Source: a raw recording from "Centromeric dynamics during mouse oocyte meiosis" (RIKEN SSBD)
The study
Confocal time-lapses of mouse oocytes in meiosis, collected to study SUMO, PIAS ligases, Sgo2 and PP2A at centromeres, and centromeric cohesion.

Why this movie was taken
It is one of several recordings of oocytes expressing a dominant-negative PIAS designed to be tethered to kinetochores through CENP-C. In this set the linker is, by its name, a non-cleavable Rec8 fragment (nc; "mut" in the file name); a companion set uses the cleavable one. Rec8 is a meiotic cohesin subunit that separase can cut. Left panel: green is mNeonGreen on the fusion, magenta is H2B-mCherry (chromosomes), as a maximum projection of 10 planes 2.6 µm apart, so depth is lost. Right panel: transmitted light, middle plane only. Field 30 µm, 0.119 µm per pixel; 147 frames about 6.02 min apart, 0 to 879 min. The stage at the first frame is not recorded. Whole-field jumps are probably the microscope re-centring. Images are smoothed, gamma 0.8, with one fixed contrast per channel for this movie, so a weak channel may show mostly background; bleaching is uncorrected. Two frames are missing and black. The recording was not chosen for its content and may be uneventful.

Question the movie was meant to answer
How do the fusion signal and the chromosomes behave over time in an oocyte carrying the non-cleavable version?

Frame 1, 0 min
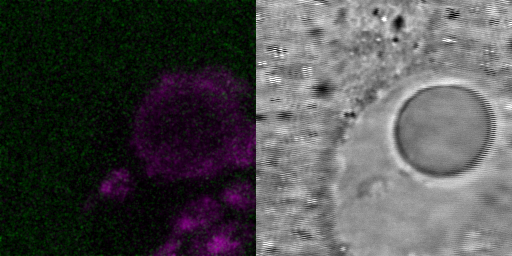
This oocyte is still in prophase I, with an intact germinal vesicle: the transmitted-light slice shows a smooth nucleus set off from granular cytoplasm, and inside it one dense nucleolus about 11 µm across. H2B-mCherry marks chromatin wrapped around that nucleolus as a rim, plus separate clumps elsewhere in the nucleus. This resembles the surrounded-nucleolus arrangement, which in other work typifies fully grown, largely transcriptionally silent oocytes able to resume meiosis. No individual bivalents can be resolved.

Normally, CDK1 activation breaks down the nuclear envelope, bivalents condense, and a spindle aligns them. At anaphase I, separase cuts Rec8 along the arms, separating homologues, while Sgo2–PP2A keeps centromeric Rec8 uncut so that sister chromatids stay paired until meiosis II.

Here, a dominant-negative PIAS is meant to disturb SUMO ligation at kinetochores through its CENP-C tether. The non-cleavable Rec8 fragment is in the linker, so it should stop separase from releasing the fusion; the oocyte's own Rec8 should remain cuttable.

The mNeonGreen fusion forms no convincing centromeric foci yet. Its faint grain, slightly stronger over the cytoplasm than the nucleus, may be low expression, autofluorescence or detector noise, so tethering cannot be judged at this point.

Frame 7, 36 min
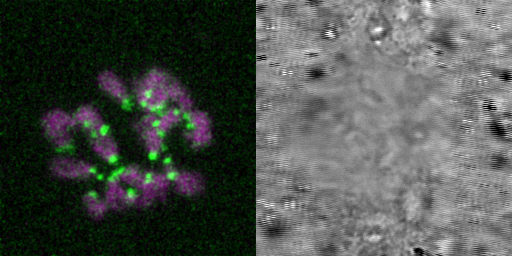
The oocyte has resumed meiosis: its germinal vesicle broke down and its chromosomes entered prometaphase I. The nuclear border blurs by 12 min as the nucleolus shrinks to about 9 µm. By 18 min both are gone and chromatin has drawn together, leaving at most a small, probably nucleolar, remnant at 24 min. CDK1-driven phosphorylation probably underlies this disassembly and the condensation that turns chromatin into stubby bodies, though not every bivalent is separable in projection.

The fusion appears on chromatin faintly at 18 min, forms bright clusters by 24 min, then resolves into discrete foci by 36 min. Many sit at chromosome ends, fitting CENP-C tethering to mouse telocentric centromeres. Envelope loss may have admitted cytoplasmic fusion; rising translation or stronger CENP-C binding could contribute. Clustered centromeres are probably being individualised by condensation and early spindle forces.

Many foci face the interior of the chromosome group with arms outward, resembling the early prometaphase belt described elsewhere; the spindle is unlabelled. Separase cleavage remains untested.

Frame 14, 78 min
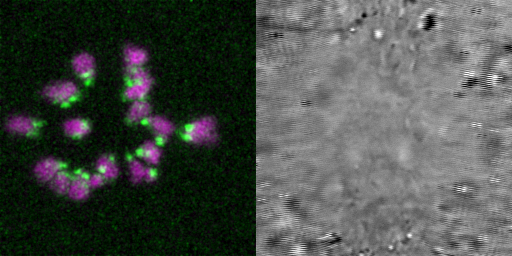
The oocyte is advancing through prometaphase I, individualising its bivalents and spreading them around an open centre. The group widens from about 20 to 25 µm along one axis but barely along the other. Tangled clumps at 36–42 min open by 60–66 min into mostly separate, more compact bodies, and by 78 min these form an incomplete ring. Continuing condensation probably contributes, though end-on views also shorten chromosomes in projection.

Fusion foci persist at similar brightness, often two or more on the inward end of a body with arms outward. This strengthens the prometaphase-belt reading: elsewhere, a microtubule ball fills the centre and chromokinesins push arms outward while centromeres engage its surface. One body lying inside the ring may simply be above or below it.

Most bodies do not yet show foci pulled to opposite sides, so widespread biorientation is not apparent. The fusion has not visibly prevented resolution or spreading, but its effect cannot be judged without a control.

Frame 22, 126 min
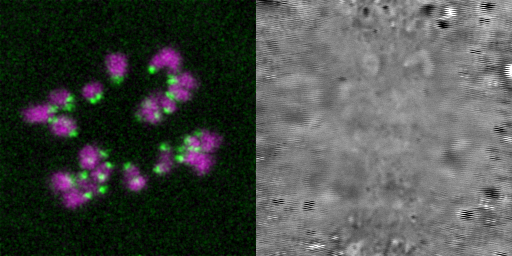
The oocyte remains in prometaphase I, and its bivalents are rearranging around the open centre rather than gathering on a plate. The overall spread barely changes, so the earlier widening has stalled while neighbours exchange places. The long chain on one side thins and breaks between 108 and 120 min. On the opposite side, an elongated body becomes two-lobed by 102 min and resolves into two bodies about 4 µm apart by 126 min. Each has its own foci, so these are probably two overlapping bivalents moving apart rather than homologues separating early. The body that lay inside the ring now sits against an outer neighbour.

Most fusion foci still face the centre. A few bodies show foci at opposite ends, notably a small one beside the right-hand cluster from 120 min, perhaps early kinetochore tension or just a side-on view. Local reshuffling fits unstable, changing microtubule attachments, which elsewhere last for hours in mouse oocytes. Fusion retention is unsurprising, since separase should still be inhibited.

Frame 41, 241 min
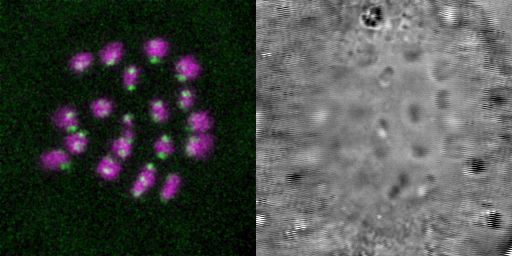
The bivalents are now filling the open centre of the prometaphase belt, and more appear to be coming under tension from opposing kinetochores. Between 144 and 181 min their crowded groups spread into an almost continuous ring about 20 µm across, with most fusion foci still facing inward, which strengthens the belt reading. Only one small bivalent lay inside it. From 205 min, and clearly by 223 min, several others occupy the interior while the outer diameter stays similar, so the group fills in rather than contracts.

The small inner bivalent carries foci at opposite ends by 181 min and looks stretched at 223 min, suggesting biorientation; other inner bodies look similar at 241 min. Elsewhere, bivalents move from the spindle surface inward as they biorient. An end-on view of a forming plate could look the same, since the spindle is unlabelled.

About 19 bodies are countable, close to the 20 bivalents expected, so homologues remain joined. The fusion on the chromosomes falls by roughly a quarter to a third from 126 to 241 min while total H2B holds steady, so overlap or depth cannot explain it. Bleaching of mNeonGreen or gradual unloading from centromeres could; separase should still be inhibited, so this is not evidence of cleavage.

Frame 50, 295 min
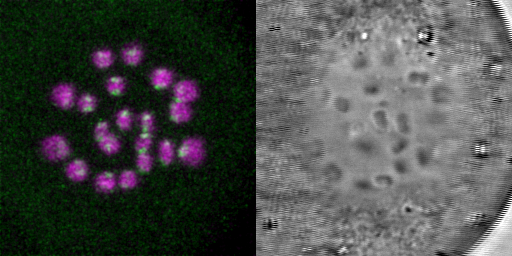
The oocyte is still in prometaphase I: its bivalents keep changing places within the spindle region but do not congress to a visible plate. The group stays about 20 µm across while inner neighbours meet and part. Two bodies lie end to end at 253–259 min and come apart by 265 min, and a new column of three forms by 295 min, with fusion foci near their junctions. The small inner bivalent keeps foci at opposite ends through 265 min, as expected under kinetochore pulling.

Meanwhile the chromosomes appear to be nearing the cell surface. The cortex enters the view from about 247–253 min, and by 295 min the group's centre lies about 18 µm from it. With the microscope following the chromosomes, this probably reports the spindle's migration from the oocyte's interior, which elsewhere precedes anaphase I (PMC6168559), although only one plane shows the cortex.

Several inner bivalents now have opposed foci along a similar axis, yet they sit at different positions along it. This suggests tension without stable alignment and weakens my earlier alternative of an end-on plate. Outer bivalents mostly keep their foci inward.

Twenty bodies are countable at 295 min, matching intact bivalents, so homologues have not separated. Whether the fusion delays alignment cannot be judged without a control.

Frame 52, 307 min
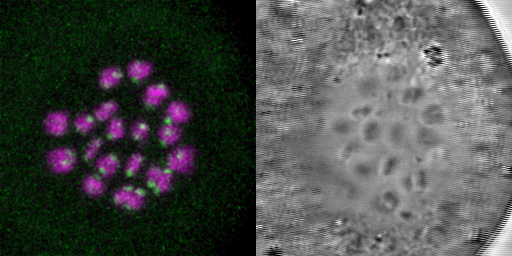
The bivalents appear increasingly coupled to one shared spindle axis, although the oocyte is still in prometaphase I without a plate. At 295 min the paired fusion foci on inner bivalents lay mostly along the column's axis; by 301 min, and still at 307 min, many are tilted by very roughly 30° in the same direction. The outer bivalents do not circle the group together, so the chromosomes have not simply turned as a block. Microtubules pulling opposed kinetochores probably realigned them, perhaps as the spindle turned or tilted; the spindle is unlabelled.

Biorientation may be spreading outward: a couple of outer bivalents now carry foci at opposite ends. A slender inner one, freed from its neighbour by 301 min, is about 3 µm long with foci at its ends, as expected under tension. Positions remain labile: the column of three broke within one frame and one member joined a chain at the edge. The group narrows slightly, to about 18 µm, too little to call congression. Eighteen bodies, two apparently double, fit 20 intact bivalents.

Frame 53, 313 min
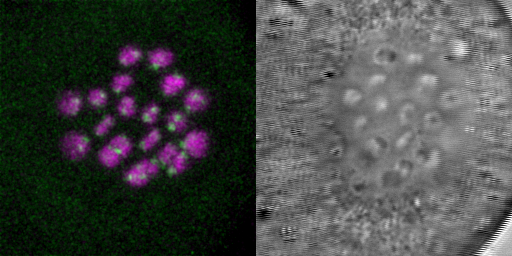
The oocyte stays in prometaphase I, its bivalents still shifting separately within a spindle region that is becoming more uniformly oriented. The paired fusion foci on several inner bivalents tilt roughly another 10–20° in the same direction as before, while the group as a whole turns only about 4°. This supports a spindle axis that is still turning or tipping and carries opposed kinetochores with it.

One outer bivalent on the lower left moves about 1 µm toward its inner neighbour, beyond the shift shared by the whole group. The two now lie end to end with bright fusion foci at their junction, probably facing centromeres overlapping in projection. Earlier end-to-end pairs came apart within minutes, so this need not be lasting. On the right, two neighbours part slightly, and the outer one now shows foci at opposite ends, a further hint of biorientation reaching the edge.

Seventeen bodies, three apparently double, still fit 20 intact bivalents. There is no plate, and separase cleavage remains untested.

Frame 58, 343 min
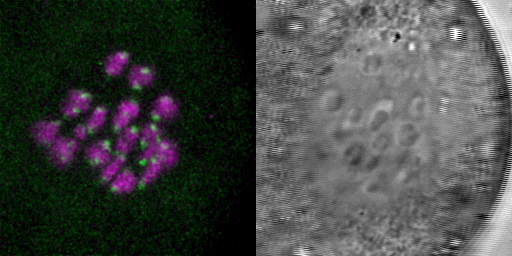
The oocyte remains in prometaphase I, but more of its bivalents now appear to be pulled along one shared axis, including some at the edge. By 331 min slender bivalents on the crowded side lie nearly parallel, and at 343 min several outer ones are elongated with fusion foci at opposite ends. This supports biorientation spreading outward. The common axis steepens by 319 min, then leans back, so it rocks rather than turning steadily as I suggested earlier.

Attachments still look labile: the lower-left end-to-end pair is side by side at 319 min and later separates. The outermost upper bivalent shows its bright focus inward at 331–337 min but outward at 343 min, perhaps because it rotated or its kinetochores changed attachments.

Bivalents crowd at the lower right, yet remain spread along the axis without a plate. About 18 bodies, some overlapping, and persistent foci show no sign of homologue separation.

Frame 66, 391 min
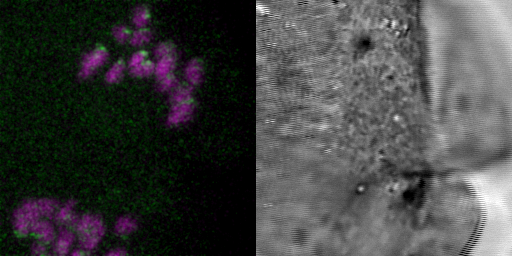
The oocyte has entered anaphase I without first forming a visible plate. Through 373 min, intact bivalents stay spread over about 15 by 17 µm, many with opposed fusion foci, although a plate lying obliquely in depth could also look scattered in projection. By 385 min they have become many smaller bodies, and the outer ones carry foci on their outward-facing ends, as when centromeres lead homologues poleward. By 391 min two groups lie about 20 µm apart, roughly along the axis those foci had shared, supporting the earlier biorientation reading.

Separase, released by APC/C activity, has probably cut the oocyte's own arm Rec8, and spindle elongation probably drives the fast final separation. Foci persist on both groups, as a non-cleavable linker should allow, though dimmer; the cleavable set is needed to interpret retention.

The spindle seems to have divided near the cortex but not pole-first. The group's centre was about 15 µm from it at 379 min, and the separation axis runs obliquely to the nearest surface. At 391 min the cortex shows a sharp cleft between the two groups' levels, probably early polar-body extrusion. Elsewhere, spindles that are not perpendicular to the cortex furrow its near side early in anaphase (PMC6168559). The upper group is ragged, and the lower one is cropped, so missegregation cannot be scored.

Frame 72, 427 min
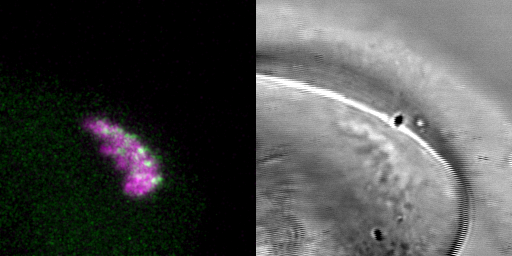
The oocyte is completing anaphase I and entering telophase, with each chromosome set gathering into a compact mass. The two groups, about 20 µm apart at 391 min, are already about 26 µm apart by 397–409 min, so spindle elongation probably continued briefly after the initial separation. The ragged upper group closes up and by 427 min is an 11 µm crescent lying a few micrometres beneath the cortex. No chromatin is seen lagging between the groups while both are in view.

The cortex deepens its cleft between the two sets by 409–415 min, supporting cytokinesis, although abscission is not shown. The upper set lies in a rounded, sharply curved lobe set off from the granular cell body that holds the other, so it is probably entering the polar body. After 415 min re-centring leaves only the upper set in view.

Fusion foci brighten again and concentrate on the crescent's cortex-facing edge, as expected for centromeres leading poleward. At 427 min this one set carries about as much fusion as both did before anaphase, although its H2B is only about half. The dimming at 391 min was therefore not lasting loss. Fresh fusion may be loading onto centromeres, so survival of foci for 36 min beyond separation need not reflect uncut linker alone.

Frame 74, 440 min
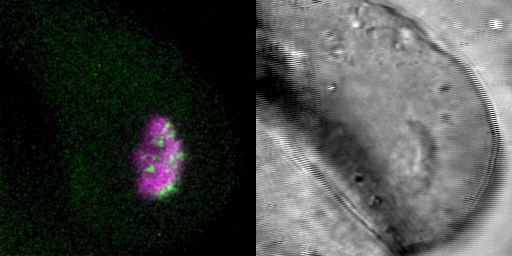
The oocyte is packing this telophase I chromosome set into a tighter mass, inside a lobe that now looks largely separate. The 11 µm crescent shortens and straightens by 433 min, becoming an oval of about 10 by 6 µm at 440 min. The chromatin stays compact, with no sign of a re-forming nucleus, consistent with oocytes elsewhere going directly into meiosis II.

The lobe is bounded by curved cortex on one side and, by 440 min, a nearly straight edge about 17 µm away that meets the cortex at a point. This fits a large first polar body or a deeply cleft oocyte. Re-centring brought the edge into view, so its formation and abscission were not seen, and the sister set is still out of frame.

Fusion foci persist. They line the cortex-facing side at 433 min but spread across the oval by 440 min, probably because the mass tilted; centromeres rearranging within it is also possible. Retention now extends to about 50 min after separation.

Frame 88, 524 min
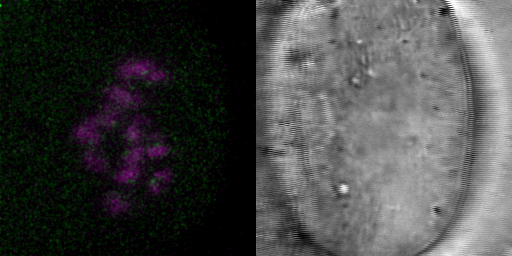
The chromosome set loosens and scatters, losing its telophase packing. The oval becomes a round mass about 8 µm across at 452 min and a dimmer disc of 10 µm at 470 min, perhaps from tilting face-on or partial decondensation; no nuclear envelope is evident. By 482 min clumps extend over 18 µm, and by 494 min separate bodies appear; they shift but form no plate. Individual bodies without a nucleus would fit entry into prometaphase II, while poor spindle support could also let them scatter.

The surrounding lobe now has a rounded lower end and is about 22 µm wide, favouring a large first polar body. Brighter chromatin briefly visible beyond its inner border at 494 min is probably the sister set.

The H2B signal thins mainly because the chromatin spreads: its area more than doubles from 458 to 500 min while the total falls only about 15%, and by 524 min about a third. The fusion drops faster. Its total on the chromatin nearly halves between 458 and 470 min and falls to about a quarter by 524 min, when foci are barely detectable. Depth or spreading alone should have lowered both labels alike, so fusion has probably been released or redistributed as the set unpacked. Nothing here shows cleavage, and overlap prevents counting separated sisters.

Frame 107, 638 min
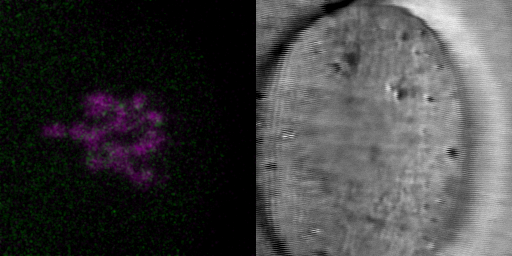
The chromosomes in this lobe are still changing arrangement without forming a plate: they disperse further, then gather again. A folded chain at 542 min gives way to a cluster with outlying bodies by 560 min. At 578 min separate bodies stretch over at least 22 µm along the lobe's long axis, with another fragment at the frame edge. By 620 min most have drawn back together, and at 638 min they form a loose group about 11 µm across with one body trailing. A weak or unstable microtubule array could repeatedly disperse and collect them; cytoplasmic flow, or rotation of the group in projection, could contribute.

The fusion was not lost at 524 min: weak foci are visible on several bodies at 560–578 min and a few at 620–638 min. Some fusion thus persists about 250 min after homologue separation, though bleaching and depth obscure how much.

The lobe is now about 24 µm wide and over 30 µm long, still fitting an unusually large polar body. No nucleus re-forms, and sister separation cannot be scored.

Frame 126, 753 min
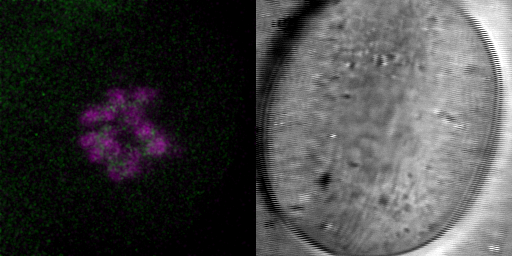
The chromosomes probably now sit on a bipolar meiosis II-like spindle: a central group with a few left near both poles. At 656, 674 and 735 min the main group lies between outlying bodies roughly 8–12 µm away on opposite sides. That axis looks nearly sideways, then lengthwise, then sideways again, and at 656 and 674 min the group is broader across it, as a loose plate seen edge-on would be.

At 698, 716 and 753 min the group appears more ring-like, about 11 µm across, without distant bodies. At 698 min a body with bright fusion foci fills its centre, as expected for a polar chromosome viewed end-on. So my earlier dispersing and gathering may largely have been a tumbling array; the spindle is unlabelled.

The lobe measures about 27 by 34 µm in this plane, so it is most likely an unusually large first polar body. If similarly deep, it holds only around 7% of the volume of an oocyte about 70 µm across, the size implied by PMC6168559. Granular cytoplasm with a stronger fusion background, probably the oocyte, lies against its inner side. Weak fusion foci persist about 360 min after homologue separation. There is no sustained anaphase II, and sister separation remains unscorable.

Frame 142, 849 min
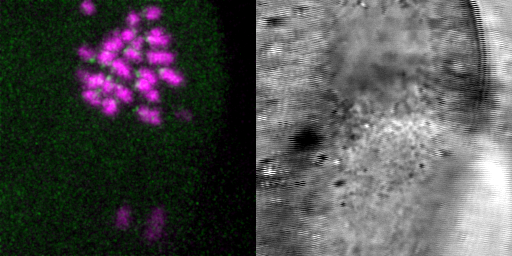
The polar body's chromosomes align into what looks like a metaphase II-like plate. The hollow ring at 753–783 min tilts by 801 min, with outlying bodies about 12 µm away, and by 831 min has become a bar about 11 by 5 µm that persists to 843 min. A face-on plate turning edge-on fits best, though final tightening could contribute. From 807 min the transmitted light adds independent support: fine striations run from the bar toward the outlying chromosomes, parallel to the line joining them, as bundled spindle microtubules would.

The other chromosome set enters the view at 831 min, and both sets share the frame at 843 min; by 849 min re-centring leaves mainly the second. Its sharp, bright bodies therefore do not reflect sudden scattering or anaphase II. It lies across a cleft in granular cytoplasm with a stronger fusion background, so this is probably the oocyte and the smaller lobe its large first polar body. Its H2B is about three times brighter in total, probably because the oocyte keeps supplying labelled histone, although depth may contribute.

Roughly 20 bodies suggest mostly paired sisters, since 40 singles would be expected otherwise, but overlap prevents a firm count. They show no plate. Fusion foci persist on many of them about 460 min after homologue separation.

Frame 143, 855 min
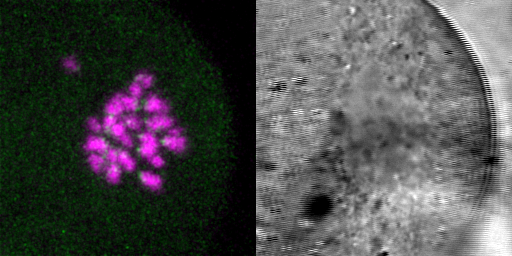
The oocyte's chromosome set stays in a prometaphase II-like state, with no plate and no anaphase II. The group moves about 8 µm in the view, but nearly all its bodies keep their relative places and the cytoplasm moves with them, so this is re-centring. The set still spans roughly 12 by 14 µm and lies within a smoother patch of cytoplasm, as expected if a spindle excludes organelles, though the spindle is unlabelled.

One body does move independently: the outlier on the upper left goes from about 8 to 10–11 µm from the group's centre and dims. It may be drifting toward a pole or slipping off the spindle. A faint body on the opposite side is no longer seen. It was probably a polar chromosome of the other set, because a similar dim body sat at the near end of the polar body in the preceding frames; the rest of that set has also left the imaged depth.

With the whole group now in view, roughly 20 bodies can be told apart, which fits mostly paired sisters. Fewer fusion foci stand out, but some persist; one dimmer frame is not loss.

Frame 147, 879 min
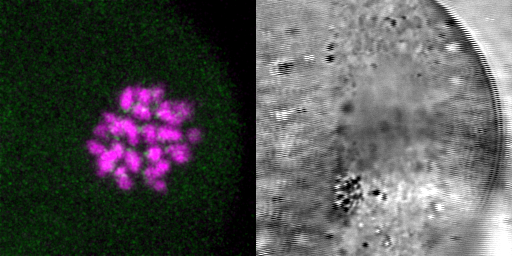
The oocyte's chromosome set gathers its outlying chromosomes into a rounder group, still without anaphase II. The body on the upper left, 10–11 µm from the centre at 855–861 min, is about 7 µm away at 867 min and indistinguishable from the group by 873 min, so it was not slipping off the spindle, as I had suggested. A body on the opposite side appears about 8 µm out at 867 min and reaches the edge by 873–879 min. They may be polar chromosomes congressing by motor transport and new kinetochore attachments. Equally, a bipolar spindle turning end-on would bring both poles over the group in projection; the roughly 12–13 µm rosette at 879 min could be a plate forming face-on, but the spindle is unlabelled.

About 15–20 bodies can be told apart as the group tightens, still fitting mostly paired sisters, though overlap could hide singles. Weak fusion foci persist about 490 min after homologue separation. A separase-resistant linker should allow this, but cleavable companion oocytes also keep some weak foci this late, so persistence alone does not show that the linker resisted cleavage; new fusion may also have loaded.

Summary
In meiosis I, arm cohesin holds homologues together while kinetochores attach to the spindle; separase then cuts arm Rec8, and protected centromeric Rec8 keeps sisters paired. This oocyte began in prophase I, with chromatin rimming its nucleolus. Its germinal vesicle broke down by about 18 min, and fusion foci appeared on the condensing chromosomes by 24–36 min. Bivalents opened into a prometaphase belt by 78 min, filled its centre by 241 min, and increasingly showed opposed foci along a shared axis by 343 min. The group neared the cortex from about 250 min, but no plate was visible.

Anaphase I began by 385 min, and two sets lay about 20 µm apart at 391 min. One entered a lobe that is most likely a large first polar body, packed beneath the cortex by 427–440 min, then loosened; by 831–843 min it resembled a metaphase II plate on a spindle that had probably been tumbling. The oocyte's own set, back in view from 831 min, gathered into a rosette by 879 min. Neither set showed sustained anaphase II.

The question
This movie answers it partly. The fusion forms centromere-like foci by 36 min. Its total on the chromosomes then fades about threefold by 379 min while H2B changes little, in cleavable and non-cleavable oocytes alike, so this is not cleavage. Foci lead the separating chromosomes at 385–391 min and brighten again by 427 min. About 25–40 min after separation, foci in three non-cleavable oocytes, this one included, kept roughly 80–130% of their pre-anaphase brightness, against 50–70% in two cleavable ones. This modestly supports a separase-resistant linker, but samples are few, new fusion may load, and cleavable foci do not vanish. Fusion then drops as each set unpacks, with either linker, and late brightness overlaps. Homologues separate in both versions, so the fusion does not block anaphase I. About 20 bodies in the oocyte suggest mostly paired sisters. Effects of dominant-negative PIAS cannot be judged without PIAS-inactive and untethered controls.

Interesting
1. Anaphase I started about six hours after germinal vesicle breakdown with bivalents apparently scattered. Tethered PIAS might weaken alignment, while a few misaligned bivalents normally do not hold off anaphase in oocytes (PMC3898714). One cleavable companion also divided from a scattered arrangement, so the linker is not the obvious cause. A plate tilted in depth could mimic this: a companion's bivalents looked scattered when its spindle turned end-on. Three-dimensional tubulin and Mad2 imaging, with a PIAS-inactive tether, would test it.

2. The first polar body was unusually large, about 27 by 34 µm in one plane, yet probably well under a tenth of the oocyte. The chromosomes had come within about 15 µm of the cortex, but the spindle axis ran obliquely to it, which may have placed the cleavage deep. Cropping and unmeasured depth leave the volumes uncertain. Whole-oocyte imaging of spindle and actin would measure them.

3. The polar body's chromosomes behaved as though on a meiosis II spindle, with fine striations in transmitted light between the plate and polar chromosomes at 807–837 min. A large polar body may keep enough cytoplasm to sustain CDK1 activity and build a spindle. Tubulin imaging and a CDK1 sensor, plus later activation, would test whether both cells can enter anaphase II.

